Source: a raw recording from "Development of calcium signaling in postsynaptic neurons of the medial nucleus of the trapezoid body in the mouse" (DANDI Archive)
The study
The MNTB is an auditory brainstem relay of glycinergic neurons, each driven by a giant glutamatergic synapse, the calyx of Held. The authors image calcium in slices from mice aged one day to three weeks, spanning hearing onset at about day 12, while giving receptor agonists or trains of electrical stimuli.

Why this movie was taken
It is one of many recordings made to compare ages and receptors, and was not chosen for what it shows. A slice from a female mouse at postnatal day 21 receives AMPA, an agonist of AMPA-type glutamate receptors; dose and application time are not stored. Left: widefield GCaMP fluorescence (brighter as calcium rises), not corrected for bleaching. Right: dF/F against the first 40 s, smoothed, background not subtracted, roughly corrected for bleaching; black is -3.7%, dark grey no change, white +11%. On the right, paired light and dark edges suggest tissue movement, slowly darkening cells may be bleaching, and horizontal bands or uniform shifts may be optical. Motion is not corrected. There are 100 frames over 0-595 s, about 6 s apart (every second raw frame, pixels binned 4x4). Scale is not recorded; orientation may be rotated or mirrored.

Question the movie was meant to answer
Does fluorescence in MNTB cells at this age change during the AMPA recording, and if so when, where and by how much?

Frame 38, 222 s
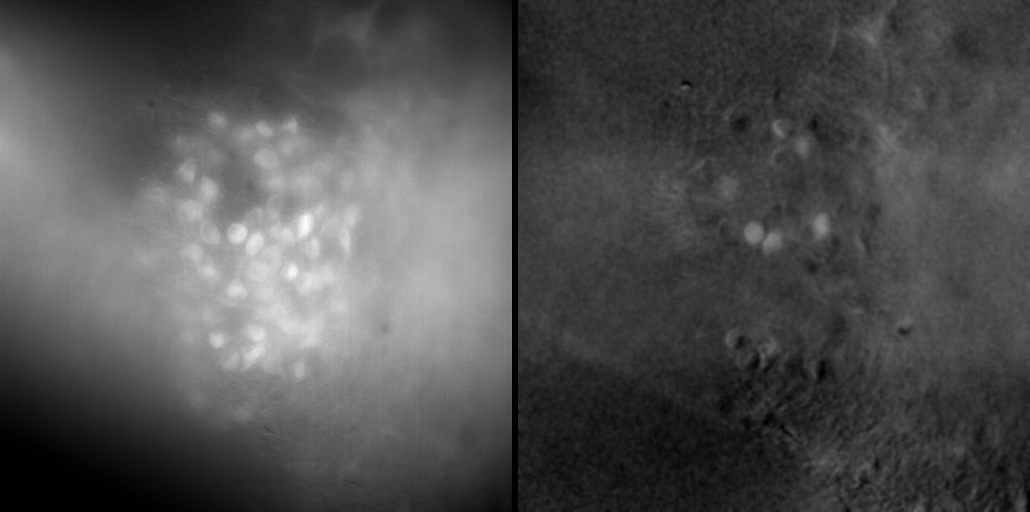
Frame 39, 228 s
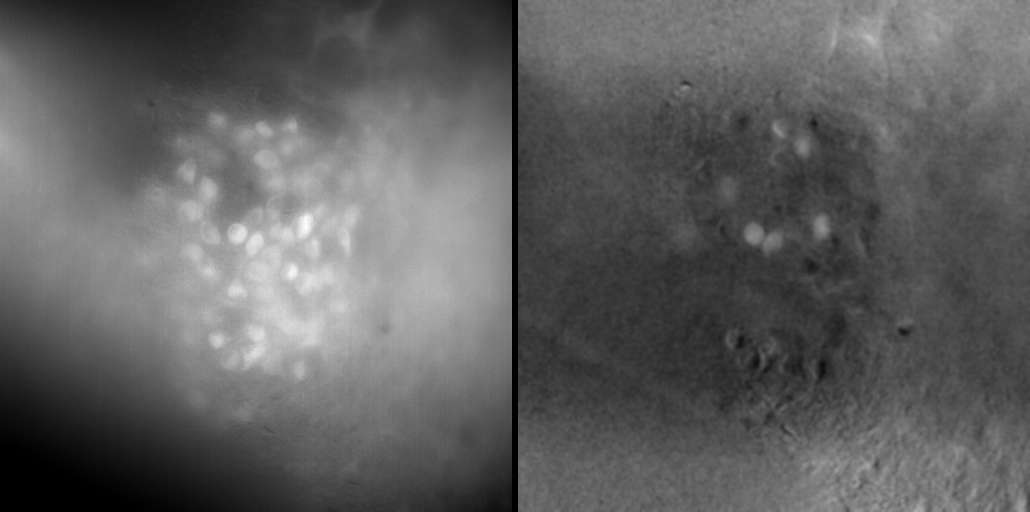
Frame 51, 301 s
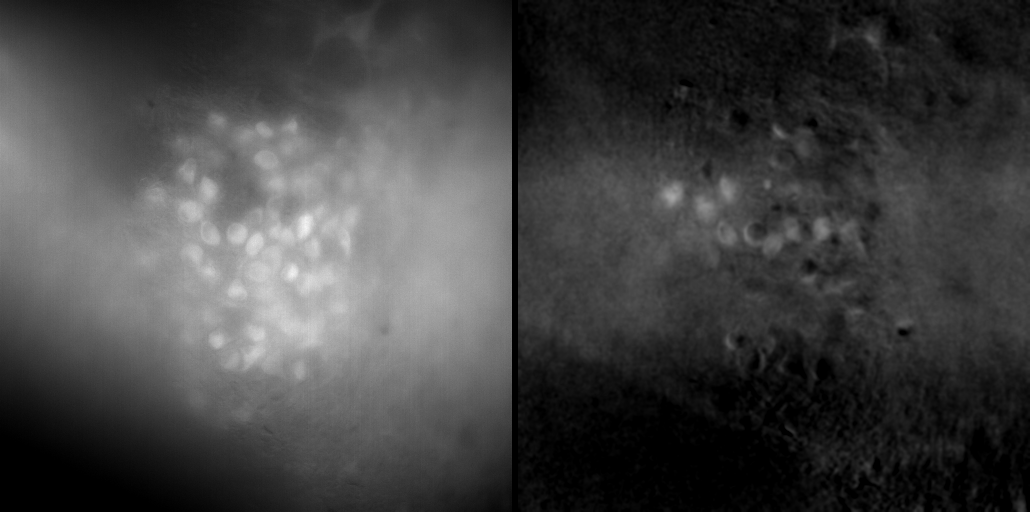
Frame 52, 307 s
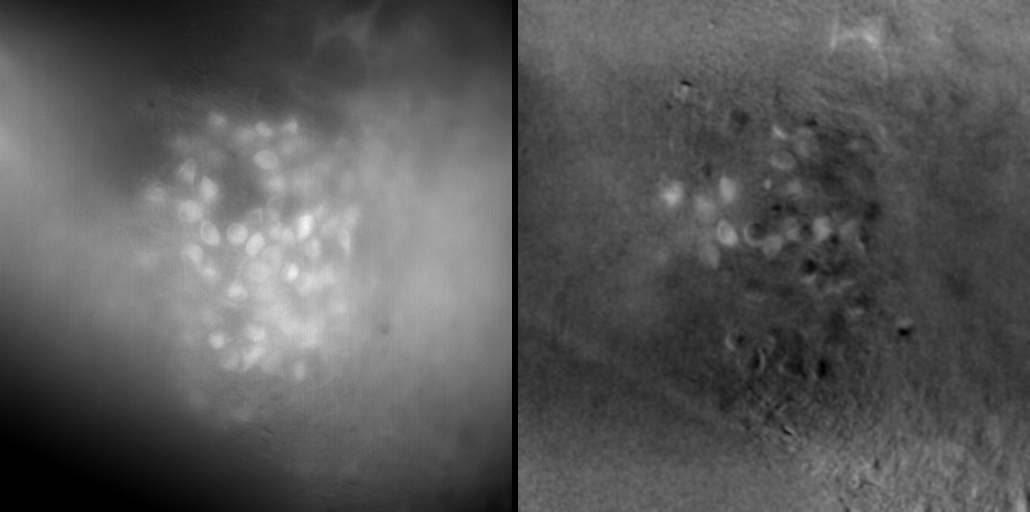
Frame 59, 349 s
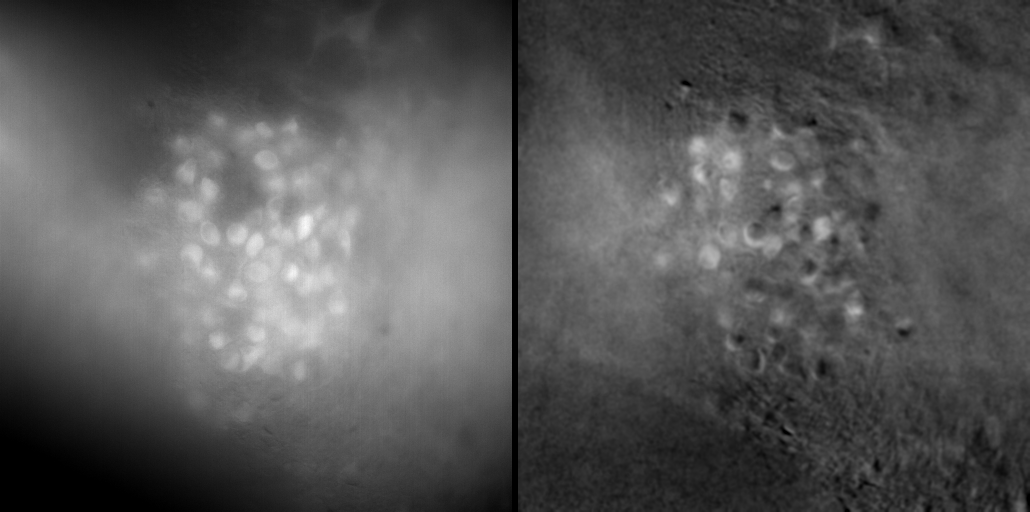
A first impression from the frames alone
Under a bath agonist, neurons raise calcium one at a time over more than three minutes instead of together. Seen: evenly filled somata rise about 3-5% above their surroundings at different times (about 210-440 s). Most fade within tens of seconds while immediate neighbours stay flat or change the opposite way. About a third of the resolvable somata take part. Known: bath AMPA bypasses the calyx, so a simple receptor response should be broadly shared and last as long as the drug. Inference: each cell may cross its own threshold (calcium-permeable receptors, potassium conductance, clearance) or fire in bouts, then recover by desensitization or extrusion. Spontaneous activity is not excluded.

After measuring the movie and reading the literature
Neurons under AMPA light up one by one
In one brainstem slice recorded for its response to AMPA, 19 of 52 visible sound-relay neurons each brightened for under a minute or so at their own time, over nearly four minutes, and one of two other AMPA slices that showed single-cell responses did the same; the cause is untested.

The tests that would settle cause (vehicle, AMPA blocker, tetrodotoxin, logged application time) cannot be run on these files. What follows establishes a pattern, not its mechanism.

MNTB principal neurons are a fairly uniform set of glycinergic relay cells, and a bath agonist that bypasses the calyx might be expected to raise their calcium together and hold it. In this P21 AMPA recording, after motion correction and local background subtraction, 19 of 52 soma-sized regions instead show discrete rises at different times. A search that does not choose somata first finds 36 local positive and 3 negative events; 35 of 36 fill the soma, and off-soma discs give 1 event in 60. Motion, focus, bleaching and banding do not explain most of them; the five latest fall near renewed motion. Each rise takes two or three frames, peaks near 2.4% and is down to 8% of peak after two minutes. Thirty begin at 216-450 s, seventeen of them at 300-354 s; one comes before 138 s, four at 138-156 s, none after 450 s. No spatial order is detectable. The local subtraction and running median would hide a small shared or lasting response, so 'instead of together' is shown for the local transients only.

The pattern is not general. Of three P21 AMPA slices, one shows it, one responds in a synchronous group (15 filled events at 174-186 s), and one has no local events. A P7 AMPA slice shows 57 filled staggered events from 180 to 570 s, although negative local events are as frequent there (60 against 61). The same-animal NMDA movie has at most 9, some doubtful, so AMPA specificity is not shown.

The best explanation, inferred, is receptor-driven calcium entry with a cell-specific delay from uneven agonist build-up and differing thresholds or clearance. Drug access alone is not excluded because cell depth is unknown, nor are handling-triggered events. Spike bouts are weakly disfavoured (0 of 5 P21 cells spiked to AMPA), and desensitisation is reported absent at nearly this age. Delayed calcium deregulation has random single-cell timing but does not recover.

The paper averages 8-12 cells per slice and calls responses robust and sustained; the text read does not mention asynchrony, and Fig. 2A's individual traces could not be viewed. Non-simultaneous agonist responses are known in hippocampus (PMC12839610). This is a new setting for a known kind of behaviour, worth checking before averages are read as single-cell sizes.

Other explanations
1. Agonist penetration alone (depth or perfusion shadow), about 22%. For: late, clustered onsets. Against: no planar or distance order. Cell depth is unknown, so not excluded.
2. Spontaneous or handling-triggered calcium events in a stressed slice, about 15%. For: one similar event at the 60 s jerk; four at 138-156 s; up to 9 filled events under NMDA in the same animal, where the paper expects little response (2.7%); no vehicle test. Against: concentration at 216-450 s and silence afterwards.
3. Stochastic delayed calcium deregulation, about 7%. For: random timing per neuron is known. Against: calcium recovers to 8% of peak; end-of-movie soma contrast is not lower in responders (0.88 against 0.83 of start, p = 0.19).
4. Local inhibition delaying some cells, about 4%. Recurrent MNTB collaterals exist in gerbil, in a minority of cells. Untested.
5. Motion, focus, illumination or processing artefact, about 2% for the bulk of events in this movie: filling, 36 positive against 3 negative, 1 of 60 discs. In the P7 movie negative events equal positive ones (60 against 61), and the filled test was not run on negative events, so its count of 57 has no matched false-positive rate; its evidence rests also on the raw dF/F frames and filled maps. In the NMDA movie some of the 7 mapped events look doubtful (one becomes a ring, one a large dark patch), so 9 is an upper limit.
Sampling: one in two raw frames (about 6 s) limits onset precision and could miss short events, but cannot spread synchronous rises over minutes. 4x4 binning and 8-bit display limit amplitude only. Widefield light from cells above or below dilutes amplitude and blurs which cell responds.

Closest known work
Nearest: PMC12839610 (opened by passages): hippocampal cultures and adult rat slices respond non-simultaneously to glutamate agonists; GABAergic cells lead, glutamatergic cells lag by about 80 s. Same: agonist, staggered single-cell calcium onsets. Differs: hippocampus, two cell classes explained by GABA release. Left as new: the same kind of staggering among glycinergic MNTB cells, with a broad onset spread, no spatial order and recovery of each rise, counted in one P21 and one P7 slice.
PMC13679670 (opened): source; same tissue and drug, reports averages, not cell timing.
PMC9313431 (opened by passages): excitotoxic glutamate causes stochastically timed calcium deregulation per neuron. Differs: culture, lasting rise.
PMC3490774 (opened by passages): 10 s glutamate, transients in 93% of dorsal horn cells, about 27 s to peak. Differs: brief pulse, most cells.
PMC4973988 (opened by passages): MNTB recurrent inhibitory collaterals in gerbil; background to rival 4 only.
PMC13197447 (seen in search only): non-calyceal inputs on MNTB; not agonist calcium imaging.

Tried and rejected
- Spatial wave or sequence: rejected for this movie. The P7 movie has a weak distance effect (Mantel r = 0.10, p = 0.013), with responding neighbours a median 96 s apart.
- Nearest-neighbour timing: p = 0.13 here, 0.045 in NMDA, 0.067 in P7, so weak local clustering is possible in the others.
- Cell lysis after the event: no support.
- Baseline brightness predicting response: no support, p = 0.84.
- P7 movie 16244252: about 9 grey levels of baseline and one flashed frame; single-cell timing not testable.
- P21 movie 16244161: whole field steps up in one frame near 115-120 s, probably optical or not separable from a diffuse response; no local events. Its few resolvable somata make the absence weak evidence.
- Movie 16244291: a whole-field step near 360 s probably makes the second group of local events; the filled test leaves only the synchronous first group. It also had 14 negative events.
- Searches 24, 25, 26, 30, 31, 33, 35, 37 found no report of this in MNTB; titles and abstracts only.

